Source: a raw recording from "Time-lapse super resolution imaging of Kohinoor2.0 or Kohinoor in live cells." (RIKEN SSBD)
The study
The dataset holds live COS7 movies of the photoswitchable green fluorescent protein Kohinoor2.0 or its parent Kohinoor, made on a SPoD-OnSPAN microscope, which reconstructs super-resolved images from polarization-modulated exposures at about 1 W/cm2. Some movies show actin; two show mitochondria.

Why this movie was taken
It is one of the two mitochondrial recordings at 2 frames per second. A live COS7 cell (African green monkey kidney line) at 37 C in 5% CO2 expresses tsCOX8-Kohinoor2.0, targeted to the mitochondrial matrix. No drug or stimulus is recorded. Greyscale is reconstructed fluorescence of labelled mitochondria. Each frame is computed from 9 exposures of 47 ms, so movement within about 0.4 s is merged. There are 290 frames, one every 0.5 s, from 0 to 144.5 s. The field is a 5.1 x 5.1 µm region within the cell, enlarged 2x to 0.01 µm per pixel. Contrast is fixed (gamma 0.8), with no added bleach or drift correction. Reconstruction suppresses background; brightness does not directly measure protein concentration, and fine grain may be noise. Mitochondria may continue outside the field.

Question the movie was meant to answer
The record states none; a reasonable one is how the shape, position and connections of labelled mitochondria behave over about two and a half minutes at this resolution.

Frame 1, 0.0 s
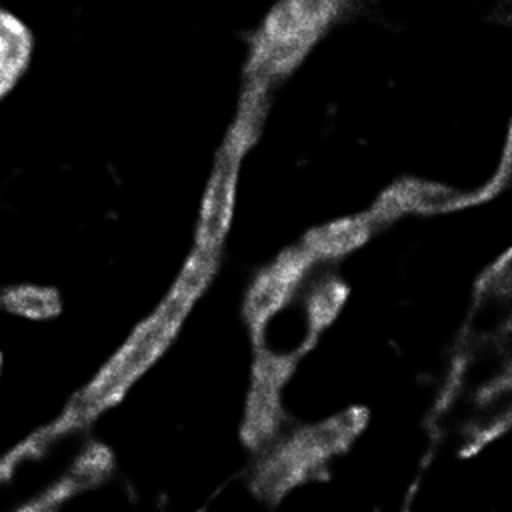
Mitochondria in this COS7 cell form a flexible network: an outer membrane wraps a folded inner membrane, which encloses the matrix where tsCOX8 delivers Kohinoor2.0. From other work, kinesin and dynein pull mitochondria along microtubules, ER and actin help constrict them, Drp1 divides them, and mitofusins and OPA1 fuse the outer and inner membranes. Only the matrix is labelled here, so those partners are invisible, and a dark gap cannot by itself prove that membranes are separate. The recording can test whether tubules slide, bend, thin, branch or break, unperturbed, over about two and a half minutes.

At the start, the network mixes several shapes. A long tubule, roughly 0.25 µm wide, crosses the field and broadens toward one end. Beside it, a second mitochondrion alternates swollen segments with narrow necks, tapers into a thin process, and bends around an unlabelled space about 0.4 µm across, nearly closing a ring with a blunt side arm. That arm could be a branch curling back or a tip approaching its own parent tubule. Below, a broad lobe abuts the same mitochondrion, with continuity uncertain. Darker matrix patches may reflect cristae, though grain limits that reading. One frame cannot show whether the necks are dividing or merely stretched.

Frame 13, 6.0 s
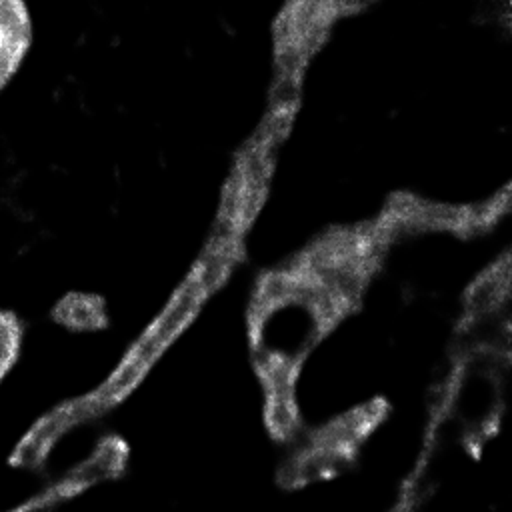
The curled side arm now meets its parent mitochondrion and closes the ring around the unlabelled space. Through 5 s a dim gap of varying width still separated the arm's blunt end from the tubule; by 6 s continuous matrix signal fills it, while the hole stays about 0.45 µm across. This could be self-fusion, with mitofusins joining the outer membranes and OPA1 the inner ones, but the arm swinging over or under its parent would look similar. Lasting continuity or matrix mixing would favour fusion.

The broad lobe below is set off by a clearer dark seam, so matrix continuity there looks weaker, though division is not established. The long tubule's neck pinches between about 1 and 5 s, then widens without breaking: constriction alone did not commit it to fission. Its far end draws into view as a blunt tip, and a small mitochondrion travels roughly 0.5 µm, probably pulled by microtubule motors. The thin process thickens too, perhaps as tension eases or matrix flows in.

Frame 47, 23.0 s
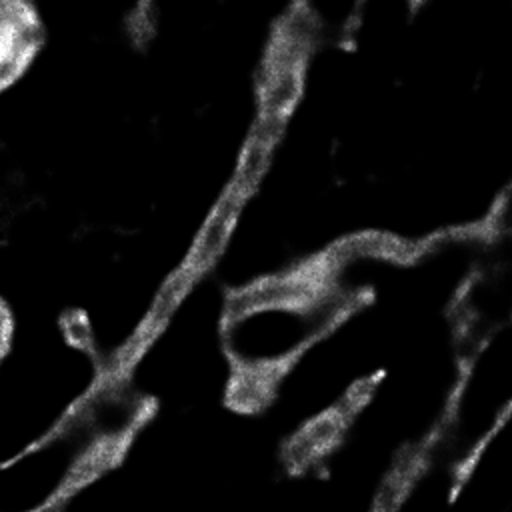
A small free mitochondrion docks onto the long tubule and becomes its side branch, the best candidate so far for fusion between two separate organelles. It hovers beside the tubule with only dim contact from 8 s, then matrix signal joins them firmly by 17 s and stays as a stalk that narrows by 23 s. If the matrices have merged, mitofusins and OPA1 probably did it; a tight tether could look the same. Nearby, a parallel mitochondrion meets the tubule's other side from about 15 s. Their shared signal broadens by 20 s, and by 23 s it encloses a small unlabelled space between them, so fusion or overlap is possible there too.

The ring mitochondrion's thin process withdraws its knobbed far end into view, while its base is drawn to a thread from about 7.5 to 10 s and refills by 12 s. It then spans to a neighbour by 20 s, so severe thinning did not commit it to division. The ring's apparent closure at 6 s now looks less secure: at 9 s a dark crescent separates the curled part from its parent, and by 17.5 s a cleft leaves that arm with a free tip. The hole lengthens to about 1 µm by 23 s, probably under tension from motors. The lobe below has separated cleanly by 9 s, through fission or because it was only touching.

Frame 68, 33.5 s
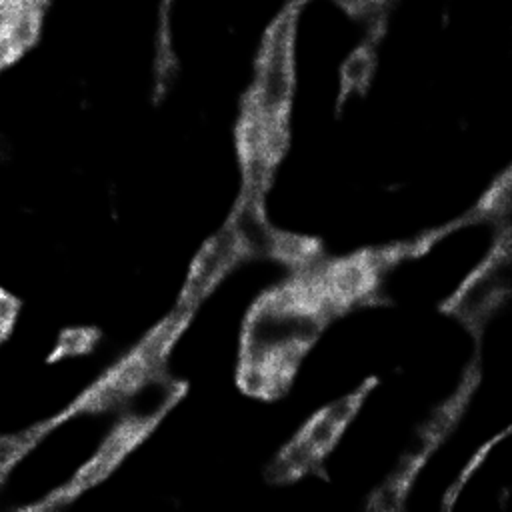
The long tubule and the ring-bearing mitochondrion link up, turning a simple tubule into a three-way junction. By 25 s the tubule has kinked sharply toward its neighbour, and a thin matrix-filled thread spans the gap from that kink; by 26.5 s it is thicker. A kink at one point suggests local pulling, probably by motors, rather than drift. A second bridge at the ring's corner appears at 26.5 to 28 s but is gone by 30 s, when the tubule's lower half is also joined to the junction only by dim signal. That half reconnects by 32 s, so the junction is remodelled rather than split. Lasting continuity favours fusion, but the new branch ends bluntly against its neighbour at 33.5 s and may just overlap it.

The docked small mitochondrion keeps its stalk through 25 s, then the link thins from about 25.5 s and is gone by 30 s as the organelle drifts away. The earlier fusion candidate was therefore more likely a tether or a transient "kiss-and-run" fusion. By contrast, the bridge between the tubule and its parallel neighbour persists, with a small unlabelled space enclosed between the two. The ring's hole shrinks to a dim slit as the arm folds back against its parent.

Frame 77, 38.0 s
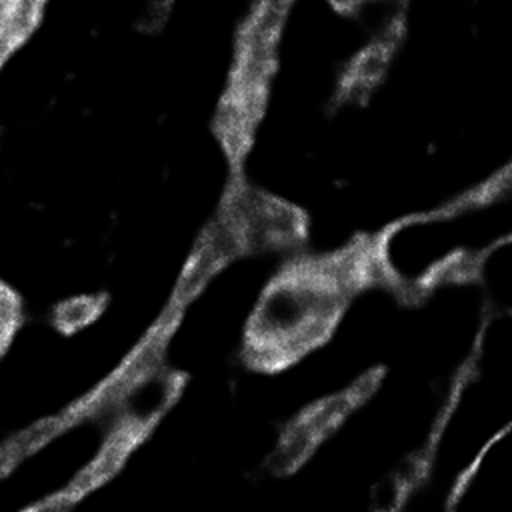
The ring-bearing mitochondrion now joins a different neighbour, this time tip to tip. Its short spur and the neighbour's pointed end reach toward each other: a faint thread spans the gap at 35 s, it thickens by 36.5 s, and matrix signal is nearly continuous from 37 s. Growth of both ends along a shared path, probably a microtubule or ER tubule, suits docking before mitofusin-driven fusion, but a tether would look alike. Meanwhile the neighbour's trailing part stretches into a thin strand, suggesting that matrix and membrane are drawn out under tension.

The folded arm and its parent merge into a rounded body by 36 s, and the slit becomes a round hole about 0.35 µm wide, consistent with self-fusion or close stacking.

The long tubule's branch swells while its neck narrows to under 0.2 µm without breaking. A dim seam between branch and ring mitochondrion from 35 s means the earlier three-way link was more likely contact or overlap than lasting matrix fusion.

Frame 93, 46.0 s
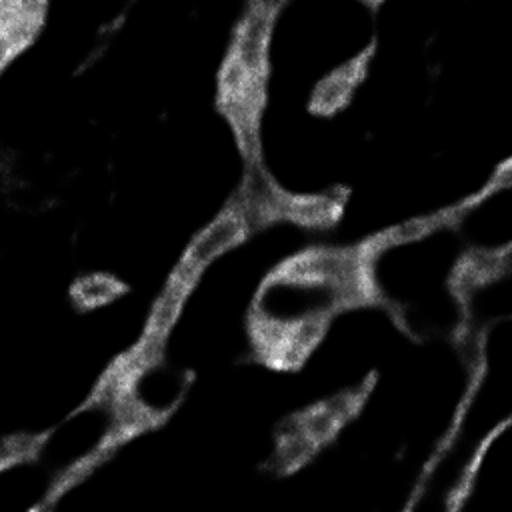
The tip-to-tip link fails within a few seconds: it is still joined at 39.5 s, dims, and has parted by 41 s. The neighbour then draws back into a rounded body, while the spur persists as a faint, thin tail. So brief a contact favours a tether, or at most kiss-and-run fusion, with recoil probably driven by motors or membrane tension.

The ring mitochondrion's other process thickens to about 0.25 µm by 46 s, probably as matrix and membrane flow in or tension eases. Its hole stretches to about 0.7 µm without breaking the surrounding rim.

The long tubule's branch presses against the ring mitochondrion again from about 40.5 to 44.5 s, then draws out into a finger and parts by 46 s, supporting contact over fusion. Its narrow neck survives and widens slightly, so fission has still not followed. Farther down, the tubule and its parallel neighbour keep their broad bridge, but the unlabelled space between them grows and its far rim opens by 43.5 s, leaving the neighbour with a hooked process. Those two contacts therefore behave differently: the bridge holds while the tip lets go. One limb beyond the bridge thins to a thread: a new candidate fission site, or simply a stretched segment.

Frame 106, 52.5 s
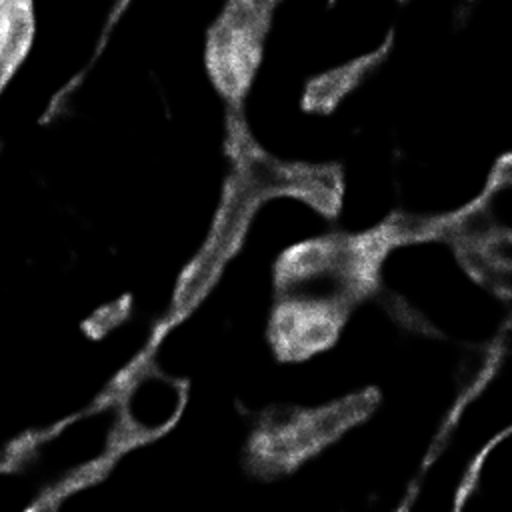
The long tubule reshapes into swollen segments joined by narrow necks without breaking. Its upper neck pinches to roughly 0.1 µm around 50.5 s, then widens again by 52.5 s, while a second constriction forms just above the lower bridge. Drp1 or ER could squeeze these sites, but pulling by motors probably contributes. The limb that had thinned to a thread thickens instead, so it was more likely stretched than dividing.

The hooked process beside the bridge bends its tip back to the long tubule, again enclosing an unlabelled space that grows to about 0.5 µm. The rim of this second ring belongs to two mitochondria, joined at the bridge and nearly so at the hook's tip. The tip's signal stays dim and intermittent, so contact is safer than fusion.

The branch swings back toward the ring mitochondrion, meeting it through a dim bridge from about 50.5 to 51.5 s, consistent with renewed contact. A very thin mitochondrial process near the edge of the field also advances about 0.5 µm, probably drawn along a microtubule by motors.

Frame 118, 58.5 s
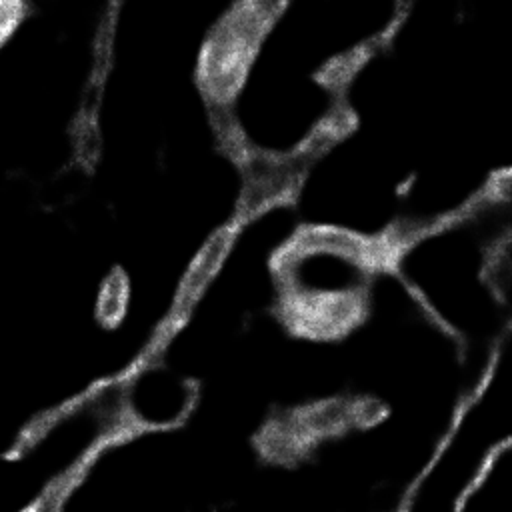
The long tubule trades partners: its branch swings away from the ring mitochondrion within about a second of 52.5 s and meets the blunt end of another neighbour. Only dim signal spans the gap at 53.5 to 54.5 s, then matrix signal bridges it from 55 s through 58.5 s, narrowing at the end. Fusion is possible, but overlap or tethering could look the same. The branch base keeps only a faint, intermittent thread to the ring mitochondrion, whose corner is drawn to a point, suggesting a tether under tension.

The ring mitochondrion sends out a thin tubule from its stalk, visible by 53.5 s, whose tip advances roughly 0.7 µm between 53 and 55 s and then recoils. It loses visible connection around 56 s and shortens to a fragment about 0.2 µm long. Motors may have pulled it out and let go, but a link too thin to detect could remain. The spur sharpens and lengthens to about 1 µm.

The ring itself stays closed as its hole clears, while the hooked process lets go of the long tubule by 58.5 s, favouring contact there. The long tubule's upper neck widens again, and its narrowest point is now below the junction.

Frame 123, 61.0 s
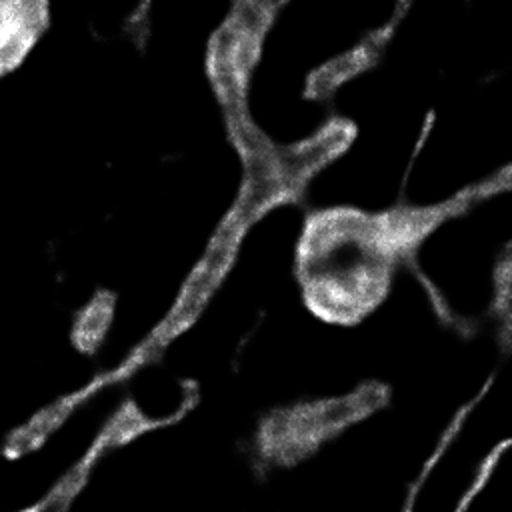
The ring mitochondrion re-extends its thin tubule, which shows that the fragment seen at 58.5 s was probably never cut off. A faint stalk rejoins it to the parent by 59 s, and its tip then advances about 0.7 µm by 61 s. A speed near 0.3 µm/s suits motor-driven pulling along a microtubule, with the stalk thinning as membrane is drawn out. The ring itself rounds up, and from 60.5 s matrix signal invades its hole, as if its arms are folding together or tilting over one another.

The long tubule's neck below the junction relaxes from about 0.1 to 0.3 µm, probably as matrix flows in, so another constriction passes without fission. Its branch touches the upper neighbour only intermittently, which favours tethering. Farther down, the bridge to the parallel neighbour dims from 59.5 s and is nearly gone by 60.5 to 61 s: the earlier apparent continuity was either contact or overlap, or has just been divided.

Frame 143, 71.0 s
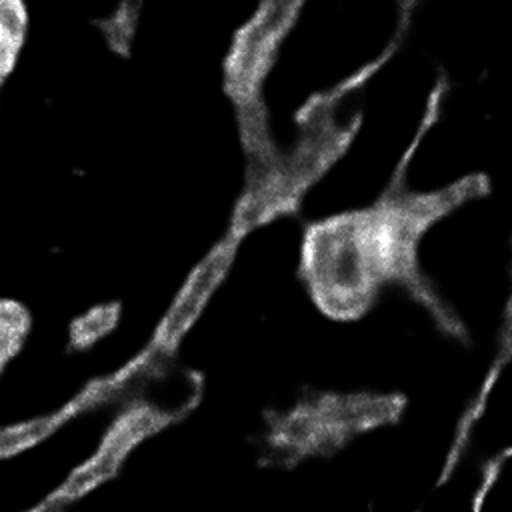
The upper neighbour now joins the long tubule's branch, making the strongest candidate so far for fusion between two mitochondria. Its tip bends down to the branch by 62.5 s, and from 64.5 s matrix signal links them, though it dims at 67.5 s and 71 s. Meanwhile the neighbour narrows from roughly 0.3 to 0.1 µm as the joined region broadens, as if matrix were flowing in or the tubule were being stretched. Its end stays distinct at 71 s, however, so overlap remains possible.

The ring mitochondrion's thin tubule loses visible continuity at 62.5 s, regains it by 64.5 s, then lengthens and thickens at its base, supporting an uncut, motor-pulled extension. Its thicker process withdraws into view with a blunt end, probably after losing tension or an attachment beyond the field. The ring's hole fills with matrix signal around 65 to 66.5 s and reopens small, as if its arms fold over one another.

Lower down, the bridge to the parallel neighbour is gone from 62 to about 65.5 s, then returns strongly by 67 s. The hooked tip closes against the long tubule over the same seconds and then loosens. Loss and return at nearly the same place favour repeated contact over lasting fusion. The neck below the junction narrows once more without breaking.

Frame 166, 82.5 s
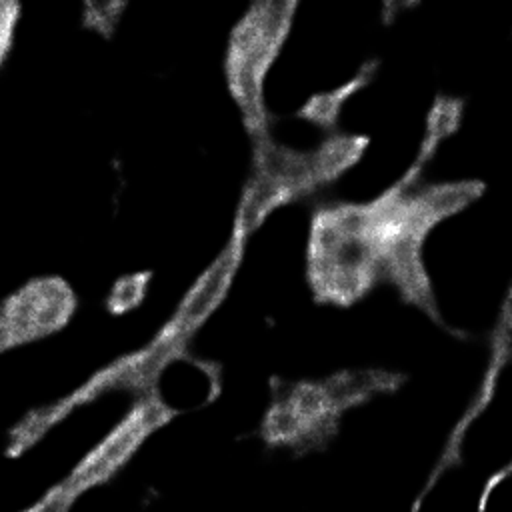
The upper neighbour of the long tubule may have divided. Its stretch leading out of the field thins through 77 to 78.5 s, then shows a gap at 80.5 and 82.5 s, leaving a segment about 0.9 µm long. Tension or Drp1 could have cut it, but a thread too thin to detect may remain. That segment keeps a distinct tip, yet its link to the branch lasts throughout: bright from 75 to 81 s, with a second contact briefly beside it near 79.5 s, and dimmer at 82.5 s. The fusion candidate at 71 s is therefore unsettled, with narrow fusion and tethering both possible.

The ring mitochondrion's thin tubule gains a knob at its tip while its stalk stays thin, probably because matrix and membrane collect there. Its lower process is drawn into a thread that touches the neighbour on its far side around 77 to 80 s, then loosens. The ring's hole fills, then returns smaller, suggesting its arms fold over each other.

The hooked process again encircles a clear space about 0.5 µm wide, with the lower bridge restored. From 78.5 to 82 s its rim thins below detection at its own base instead, while the tip holds to the long tubule. This suggests a stretched membrane with little matrix rather than a break, because it refills at once. The small free mitochondrion is joined by a dim thread to a larger mitochondrion from 74 to 76 s, and the long tubule's limb withdraws into view as a blunt end.

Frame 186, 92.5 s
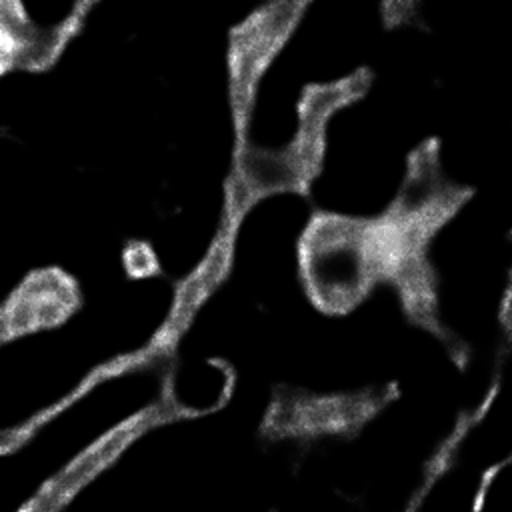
The upper neighbour and the long tubule's branch now look fused, which strengthens the candidate left open at 82.5 s. Their link stays dim through 89 s and the branch keeps its own blunt tip, but by 91 s the ends press together and by 92.5 s one bent tubule about 0.25 µm wide runs through the junction. Loss of both tips is what mitofusin- and OPA1-driven fusion would give, though this continuity is only seconds old. The neighbour's far end stays free apart from a faint trace near 86 to 89 s. The tubule's neck above the branch thins below 0.1 µm at 89 s, then recovers without fission.

The ring mitochondrion pulls its knobbed tubule back into a short, broad stump, mostly after 89 s, supporting an uncut extension whose motor pull has slackened. Its lower process spreads against the thin neighbour from about 87.5 to 91 s, then draws back to a tapered tail by 92.5 s, so that contact too is temporary. Its hole reopens to about 0.45 µm, so that folding is reversible.

The hooked process opens by 89 s, nearly closes at 91 s and opens again, consistent with contact. The lower bridge beside it thins to a strand about 0.1 µm wide.

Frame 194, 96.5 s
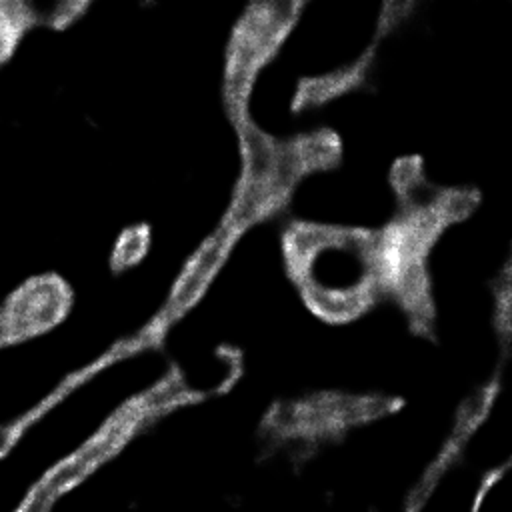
The upper neighbour and the long tubule's branch separate, so the fusion I described at 92.5 s now looks like overlap, tethering or at most kiss-and-run fusion. The branch's own tip re-emerges by 94 s, the link narrows through 95 s, and by 96 s a gap divides the two ends. The neighbour's far end now joins the mitochondrion at the field's edge through a thin thread, after about 16 s with almost no visible link. It may have stayed connected by an undetected strand, or divided and made contact again; matrix signal cannot tell which. Pull from that side could have helped detach it from the branch.

The branch's junction fills and its upper neck widens from about 0.1 to 0.2 µm, probably as matrix redistributes once tension eases.

The lower bridge thins and parts around 95 to 96 s, leaving only a faint trace, and the hooked process nearly closes at 96 s before reopening. The ring's hole rounds to about 0.5 µm while its lower tail retracts.

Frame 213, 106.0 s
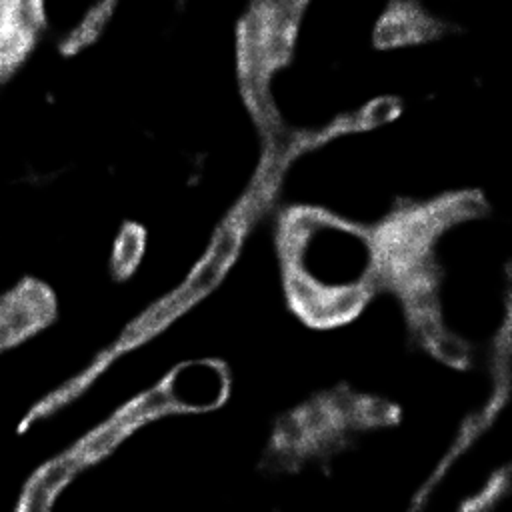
The long tubule's branch, freed from its upper neighbour, is drawn into a slender process. Its blunt stub doubles to about 1.2 µm, mostly by 101 s at roughly 0.1 µm/s, then stalls with a small knob at the tip. The wide junction narrows as the branch lengthens, so junction membrane and matrix probably feed the extension while motors pull the tip.

The hooked process now closes into a thin-rimmed ring by about 103.5 s and stays closed through 106 s. Its bridge to the long tubule has vanished by 98.5 s, so this rim, unlike the earlier one, belongs to a single mitochondrion. Self-fusion becomes plausible, though tight contact is not excluded. The long tubule's limb withdraws to a pointed end with no bridge to it.

The upper neighbour's link to the edge mitochondrion thickens from 98.5 s, and the neighbour then shortens and swells as if drawn back into that partner. A lasting strand or renewed fusion would both fit.

The ring mitochondrion absorbs its knobbed stump. Its lower tail touches the neighbour around 103 to 104.5 s, then lets go. Its hole clouds, then opens to about 0.6 µm, and the tubule's shoulder relaxes.

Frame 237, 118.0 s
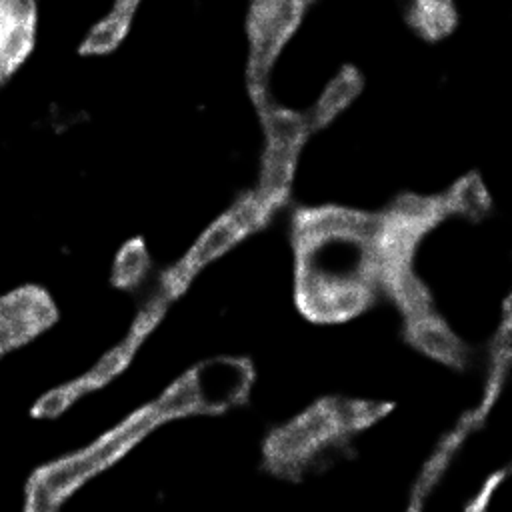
The long tubule's outstretched branch recoils and thickens, probably because motor pull slackens and matrix and membrane redistribute along it. It shortens from about 1.2 to 0.8 µm, mostly by 114 s, then swings away from the ring mitochondrion. By 118 s a dim, narrow base sets it apart from the junction, a possible fission site, though matrix still appears continuous.

The tubule's lower limb stays smooth through 114 s, then kinks and becomes beaded within about 4 s. The small free mitochondrion rounds up at 114 s and approaches that kink, with only a dim bridge at 118 s, so this looks like tethering. The limb is faint and narrow beside the contact; ER- or Drp1-driven constriction could act there, but so could local pulling.

The hooked process stays closed throughout while its hole shrinks slightly and its rim thickens unevenly. About 15 s of closure strengthens the case for self-fusion, though stable contact remains possible. The ring mitochondrion's hole narrows as its surrounding arms broaden, while the upper neighbour rounds up.

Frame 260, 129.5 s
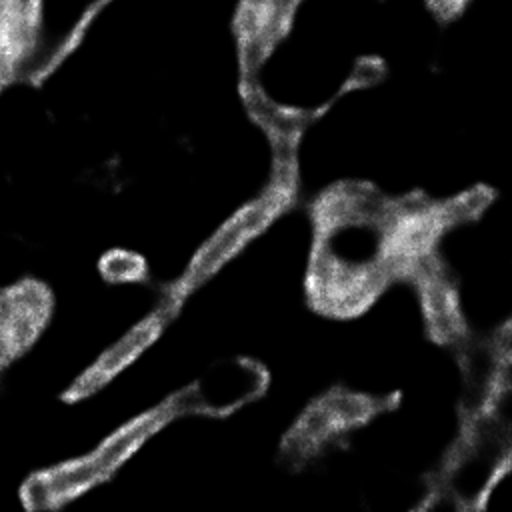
The long tubule's branch is drawn into a bulb about 0.3 µm wide on a threadlike stalk. Its base refills by 120 s and stays broad through 125.5 s, so the possible fission site at 118 s recovered. By 127.5 s the stalk thins, reaching 0.1 µm or less by 129.5 s. Motor pull or membrane tension could draw matrix into the tip; Drp1 could constrict the stalk, but it has not visibly cut.

The hooked process opens by about 122.5 s and stays open on the same side through 129.5 s. Its free end is blunt at 123 and 128.5 s, as expected of a tip that has let go of its parent. This weakens the self-fusion I favoured at 118 s, though a rim thinned below detection could look open.

The ring mitochondrion's lower process reaches its thin neighbour by about 120.5 s and keeps contact. That neighbour then spreads into a dim web, while the process keeps a blunt end, so contact is safer than fusion. The small mitochondrion stays tethered to the long tubule until about 127.5 s, then pulls back and rounds up with only dim signal between them, and the limb loses its beading without dividing.

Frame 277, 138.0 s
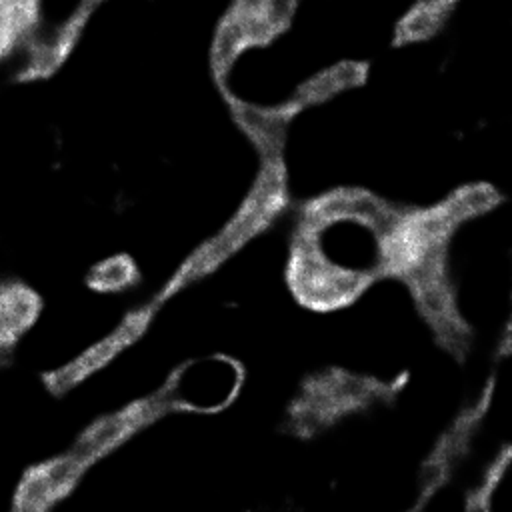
The long tubule's branch refills along its threadlike stalk instead of dividing there. The stalk thickens from 132.5 s, and by 138 s the branch is a blunt process about 0.25 µm wide, so matrix has probably flowed back from the bulb or junction as tension eased. The upper neighbour re-enters and meets it through a thin strand at 135.5 s; at 136 s the two look like one continuous tubule, but the join draws out to a thread again and a gap separates them by 138 s. Continuity lasting about a second again favours contact or at most kiss-and-run.

Constriction shifts to the lower limb, which thins to about 0.1 µm beside the small mitochondrion while its tip flares. Pulling at both ends could stretch it; ER or Drp1 could also squeeze there, but it remains continuous.

The hooked process stays open on the same side until about 135.5 s, then recloses from 136 s into a complete rim under 0.1 µm thick. An opening that lasts about 13 s suggests that contact was lost and re-formed, though an undetected thin rim remains possible. The ring mitochondrion's lower process tapers toward its neighbour near 135 s, then retracts to a free tip, supporting contact over fusion.

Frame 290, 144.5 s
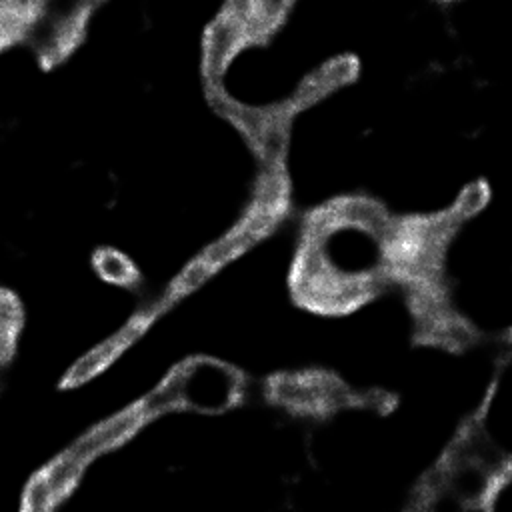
The long tubule relaxes its lower constriction without dividing. The waist beside the small mitochondrion refills from about 0.1 to 0.2 µm while the flared tip tapers, and the upper neck widens too, probably as tension eases and matrix redistributes. The small mitochondrion regains a dim bridge to the limb by 143.5 s, consistent with another tether.

The ring mitochondrion keeps its hole near 0.5 µm. Its lower process broadens into a blunt foot by 142.5 s, then one corner is drawn toward the thin neighbour, with faint contact by 144.5 s. Its spur shortens into a knob on a narrow neck, so membrane is being redistributed between its arms.

The hooked process stays closed and its rim thickens. That fits renewed close contact or self-fusion, but does not decide whether the rim was truly open from 122.5 to 135.5 s. A lobed neighbour closes to within about 0.2 µm of it and gains a dim bridge by 143.5 s, without secure continuity.

Across the recording, most links and constrictions proved reversible; no fusion or fission is established by matrix signal alone.

